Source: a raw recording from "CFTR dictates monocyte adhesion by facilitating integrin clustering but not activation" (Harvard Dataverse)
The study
The authors ask how CFTR, the channel mutated in cystic fibrosis, affects monocyte adhesion and the integrins involved. Flow-chamber recordings were made on three days, with or without the chemokine CCL2 and with 0, 10 or 50 µM CFTR inhibitor.

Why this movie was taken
It is one of many fields recorded to compare these conditions, not chosen for what it shows. Here there is 50 µM inhibitor (compound and timing not recorded) and no CCL2 (inferred from the folder label). The cells' source is not recorded for this assay; other folders use human blood monocytes. The paper describes a chamber coated with P-selectin and ICAM-1. Single-panel transmitted light with DIC-like relief; no fluorescence, so integrins cannot be seen. Dark bands at top or bottom appear to be channel walls. Flow runs right to left (inferred); shear stress and time since perfusion began are unknown. All 30 raw frames, 0.1 s apart (inferred), 0 to 2.9 s, about 0.97 µm per pixel (inferred), fixed contrast, no registration. 'Adherence' names the assay, not each cell's behaviour; so short a clip cannot show slow changes.

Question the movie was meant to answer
How do monocytes given CFTR inhibitor without CCL2 behave on the coated surface under flow?

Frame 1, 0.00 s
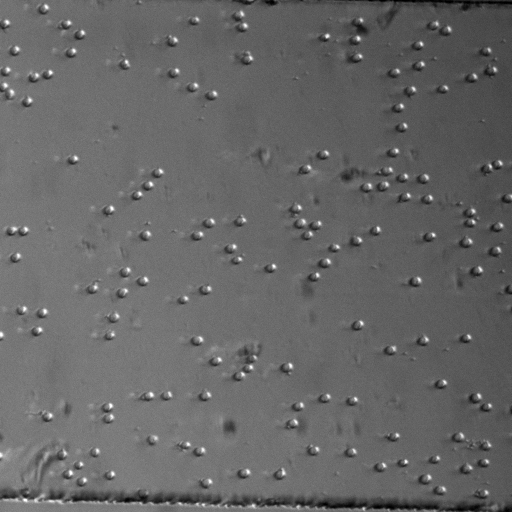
Monocytes are being tested here on a minimal stand-in for inflamed vessel wall: P-selectin to catch them and ICAM-1 to hold them. In well-studied leukocytes, PSGL-1 on microvilli forms fast, short-lived bonds with P-selectin, so a captured cell rolls as bonds break behind and form ahead. Chemokine signalling, such as CCL2 through CCR2, then switches β2 integrins (LFA-1, Mac-1) to high affinity, and their grip on ICAM-1 stops the cell. VLA-4, another monocyte integrin, mainly binds VCAM-1, which is not described in this coating. CCL2 is absent here and CFTR is inhibited, so the question is whether losing channel function alone changes the balance between rolling, arrest and release.

Well over a hundred cells lie at or close to the coated floor, nearly all in similar focus, which suggests that many have been captured or have settled there. They are compact and round, with no broad lamellipodia, so they have not visibly spread or begun crawling. Most sit singly, with some pairs and loose chains; the chains could reflect cells helping neighbours attach, or chance. One frame cannot separate rolling from firm arrest, or either from cells drifting just above the surface; displacement against the flow will decide that.

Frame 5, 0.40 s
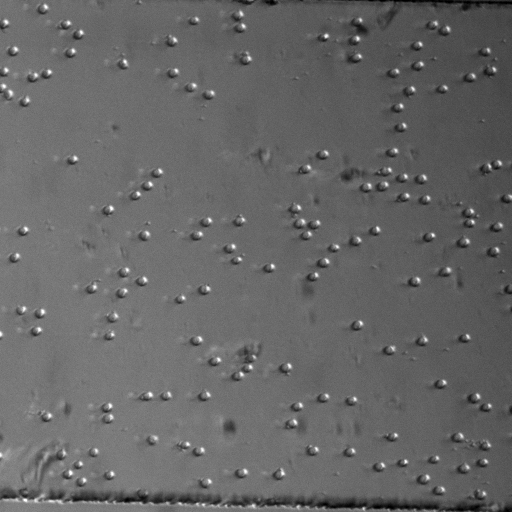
Most monocytes are rolling slowly rather than drifting free. They creep downstream by different amounts, typically about 6% of a cell diameter (roughly 2 µm/s) and in the fastest rollers about a fifth of a diameter, while fixed surface marks stay put. A few hardly move, though 0.4 s is too short to call that firm arrest. This unevenness probably reflects brief P-selectin–PSGL-1 tethers forming and breaking at different rates from cell to cell.

One monocyte on the upstream side shows what losing those tethers looks like: it creeps until 0.2 s, fades and blurs in place at 0.3 s, then reappears about two and a half diameters (about 30 µm) downstream at 0.4 s. Its last bonds probably failed, so flow carried it off over a hundred times faster than its neighbours. At the downstream edge, the leading cell of a pair slides half a diameter by 0.1 s, streaks across the edge at 0.2 s and is gone by 0.3 s, while its partner stays; probably another release. This contrast argues that the slow majority are held by adhesive bonds. It cannot show whether CFTR inhibition, or which integrin, contributes.

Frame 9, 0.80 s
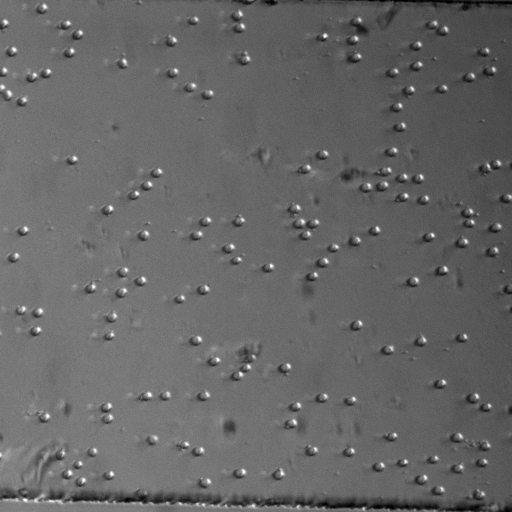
Monocytes keep rolling slowly and bound to the coated floor, and nobody is lost from the main field in this interval. Most advance only about 6% of a diameter, while a few faster rollers cover about a fifth to a quarter. One upstream near the lower wall speeds up after 0.6 s and covers about half a diameter before slowing. Such uneven steps fit tethers on each cell turning over at different rates, probably P-selectin–PSGL-1.

The monocyte that slipped about two and a half diameters earlier is now rolling slowly again: it stays in view and gains only about a quarter of a diameter here. New bonds presumably formed quickly enough to brake it within about 0.1 s, so losing tethers need not mean detachment.

A minority barely shift, and they are scattered among the rollers, near the field centre, near the lower wall and at the downstream edge. They could be arrested by integrins or simply pausing between steps; all cells remain compact, without visible spreading. Nothing here isolates the inhibitor's effect.

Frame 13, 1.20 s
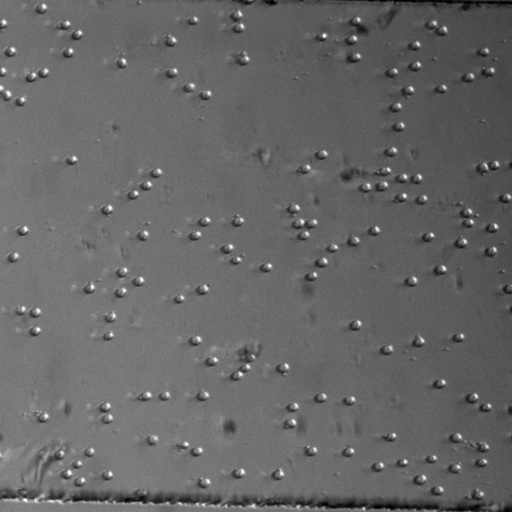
Adhesion still sets the pace: the monocytes stay bound and keep rolling, with no clear release or new capture in the main field. Most again creep about 7% of a diameter, and the fastest cover about a quarter. Close neighbours share nearly the same flow yet move unequally. In one downstream pair, the leading cell hardly shifts while the one behind gains about a fifth of a diameter and narrows the gap. Such differences point to each cell's own bonds, perhaps its number of P-selectin–PSGL-1 tethers or some integrin engagement, rather than to a uniform drift.

One upstream monocyte is not simply round: it carries a pointed tip throughout while it creeps along. The tip points across the flow, not back upstream as a stretched tether should, so it may be a membrane protrusion or an attached fragment. Lying across the flow, it would sit near the axis about which a rolling cell turns, so rolling need not sweep it round. Without untreated cells for comparison, this steady rolling cannot be credited to CFTR inhibition.

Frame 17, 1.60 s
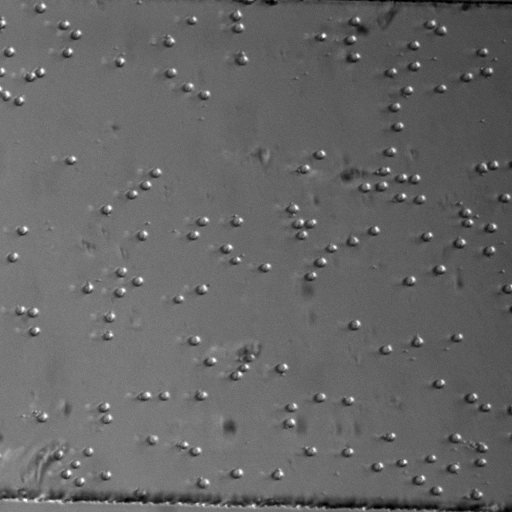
The monocytes are still held to the floor and rolling slowly, with no clear capture or release in the main field. Most creep less than a tenth of a cell diameter, so the bonds lost behind these cells are apparently being replaced in time.

The clearest event is near the downstream edge, where one monocyte rolls about a quarter of a diameter and nearly closes on a partner that advances less than a tenth. Rolling at unequal speeds can thus bring cells together, so some pairs and chains need not come from one cell helping to capture another.

Near the field centre, one small monocyte stays essentially in place while its immediate neighbour edges downstream. Since the start the still one has crept only about a tenth of a diameter and the neighbour about a third, so its grip is persistently stronger, or its load smaller. Integrin-mediated arrest is possible there, but a dense set of selectin tethers could look the same. Cells remain compact, with no visible spreading, and any effect of CFTR inhibition still cannot be separated.

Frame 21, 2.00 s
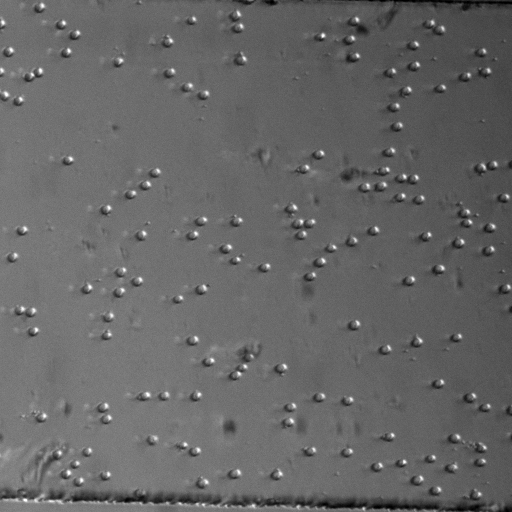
Rolling continues on replaced bonds, and one monocyte now shows that its pace can change within a fraction of a second. This cell, upstream of two others in a row near the lower wall, edges forward about a tenth of a diameter until 1.8 s, then slips faster, covering about two-fifths of a diameter in all. Its two downstream neighbours scarcely shift, so a surge in flow is an unlikely cause. Probably a load-bearing P-selectin–PSGL-1 tether broke and the remaining or new bonds limited the slip, a milder version of the early jump of about two and a half diameters.

Most others creep about 6% of a diameter, and the fastest downstream cells about a quarter. Several, scattered among the rollers, show almost no displacement, but the slipping cell warns that a brief stall is not integrin arrest. No clear release or capture occurs in the main field; one cell at the downstream edge leaves view, consistent with rolling out. The inhibitor's contribution remains unresolved.

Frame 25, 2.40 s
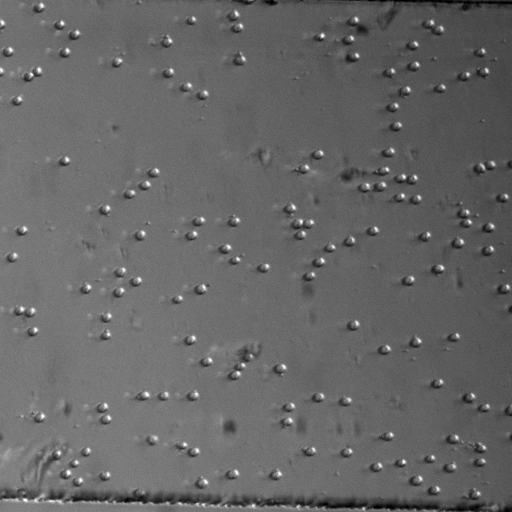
Rolling on short-lived tethers continues across most of the field, but one monocyte at the downstream edge probably lost its grip. At 2.0 s it is still sharp; at 2.1 s only a faint blur remains there, and by 2.2 s it is gone while its neighbour creeps on. Leaving view so quickly required most of a diameter within 0.2 s, far faster than ordinary rolling here. Its bonds therefore probably failed, though the edge hides whether it was fully released or merely slipped and was recaptured.

In the row near the lower wall, the monocyte that slipped in the last interval rolls on by about a quarter of a diameter, while the next cell downstream scarcely shifts. Its faster pace has thus outlasted one slip, perhaps because it carries fewer tethers. A lone downstream cell instead nearly stalls, then gains about a third of a diameter, mostly after 2.2 s. Stalling and stepping fit individual bonds taking load and breaking.

Most others creep less than a tenth of a diameter. The inhibitor's effect remains unresolved.

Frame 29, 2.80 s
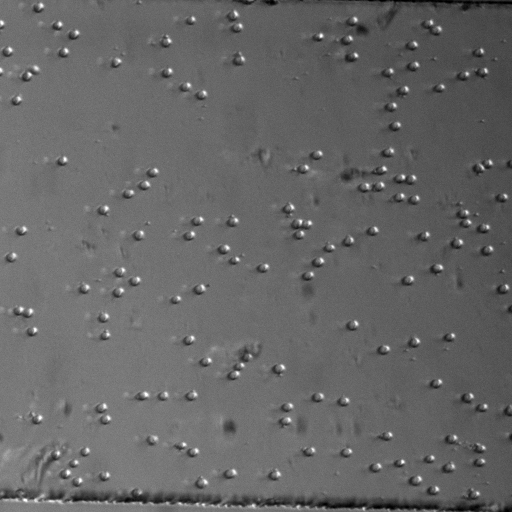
The monocytes remain caught between capture and arrest: bonds hold nearly all of them while letting them roll, and no clear release or capture occurs in this interval. One upstream cell shows a sudden failure and recovery of grip. It barely moves until 2.5 s, slips about two-fifths of a diameter overall, mostly by 2.7 s, then brakes as its close neighbours keep creeping less than a tenth. Probably a loaded P-selectin–PSGL-1 tether broke and other bonds took up the force. Another upstream monocyte covers about a third of a diameter in a more spread-out way, so fast rolling need not mean one abrupt slip.

In two pairs, the trailing cell gains on its partner while veering slightly across the flow, perhaps deflected by the partner or the disturbed flow around it. One of these, near the downstream edge, turns blurred at 2.8 s beside its sharp partner, so it has probably just begun to slip.

Several cells hardly move, including one near the lower wall; brief integrin engagement or a dense set of tethers could explain this. Without CCL2, rolling predominates in this short clip, but whether CFTR inhibition alters it requires untreated fields.

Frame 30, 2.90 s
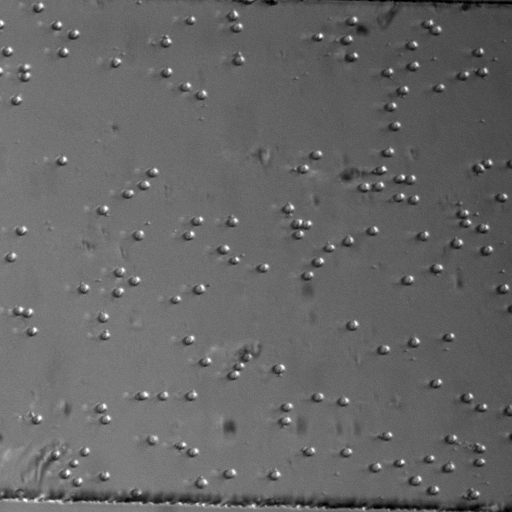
A bond failure in one downstream monocyte ends the clip, while nearly all the others stay held to the floor. This cell, the trailing member of a close pair, advances about three-quarters of a diameter in 0.1 s, far faster than the barely detectable creep around it. It was already slightly smeared at 2.8 s, so the slip had probably begun. Most likely its loaded P-selectin–PSGL-1 tethers gave way.

It passes around its partner, veering slightly across the flow, and ends beside it. The partner also moves about an eighth of a diameter, more than its neighbours, so contact or disturbed flow between the two probably pushed it and strained its own bonds. The recording stops before showing whether the slipping cell is recaptured or released.

Over 2.9 s, these CCL2-free monocytes mostly rolled, with occasional slips and no visible spreading. That describes their behaviour under inhibitor; CFTR's role needs the untreated fields.

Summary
Monocytes rolled along the coated floor for nearly the whole clip, held by adhesive bonds that failed and were replaced. In other leukocyte work, P-selectin–PSGL-1 tethers support such rolling, and chemokine-activated β2 integrins stop it on ICAM-1. That chain is inferred here, because no molecule is labelled.

From 0 to 2.9 s, the typical cell moved downstream by about half a diameter (middle half 0.4–0.7), or roughly 2 µm/s. Neighbours sharing the same flow moved unequally while the field's overall pace stayed steady, so each cell's own bonds probably set its pace. Grip sometimes failed abruptly: one monocyte jumped about two and a half diameters (about 30 µm) at 0.3–0.4 s, then rolled slowly again. Smaller slips came at 0.6–0.8 s, 1.8–2.0 s and 2.5–2.7 s. One cell at the downstream edge slid out of view by 0.3 s and another at 2.1–2.2 s, probably released. A last cell slipped about three-quarters of a diameter between 2.8 and 2.9 s, its fate unseen. A few cells barely moved. No clear capture from the stream was seen in the main field, and cells stayed compact without visible spreading.

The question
Under CFTR inhibitor without CCL2, these monocytes mostly rolled slowly. A few nearly stopped, and a few slipped or were probably released. The movie answers the question partly. Comparing 0.00, 0.80, 1.60, 2.40 and 2.90 s shows steady, unequal displacement against fixed surface marks. Frames at 0.2–0.5 s show slip and braking, and 2.0–2.2 s shows probable loss of grip. The clip is too short to prove lasting arrest, and most cells were already on the floor at the start, so capture rate is unknown. It cannot identify integrins.

Other fields of the same day give context. Over the same 2.9 s, cells in another inhibitor field moved a median of about 0.5 diameter and those in two fields without inhibitor about 0.5 and 0.8, all without CCL2, so rolling itself shows no clear inhibitor effect beyond the spread between fields. In one CCL2 field without inhibitor the median was under 0.1 and about three-quarters of cells were nearly still. The contrast thus appears with chemokine. This fits work placing CFTR in β2-integrin clustering during chemokine-induced adhesion (PMC13685610), but a few fields with unknown shear cannot prove it.

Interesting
1. One lone monocyte near the lower wall stayed essentially fixed for 2.9 s, while a small one near the field centre crept about a fifth of a diameter. The fixed cell may have engaged integrins without CCL2, since in neutrophils P-selectin alone can activate nearby β2 integrins within sub-seconds (PMC9692129), or be snagged or densely tethered. The stillness is clear, its cause uncertain. Longer recordings with β2-blocking antibody, or P-selectin alone, would test this.

2. The long early slip ended in slow rolling, so a cell can lose grip and regain it within about 0.1 s. I am confident of the slip and braking, less so that tether rupture caused it. Faster imaging with graded PSGL-1 blockade could test whether slips lengthen as bonds become fewer.

3. Trailing monocytes closed on slower partners in several pairs, and the final slipping cell passed around one. Unequal rolling may therefore build clusters without cell-assisted capture. The approach is clear, but its contribution to clustering is not. Tracking pair formation at different cell densities, with and without L-selectin blockade, would separate these routes.

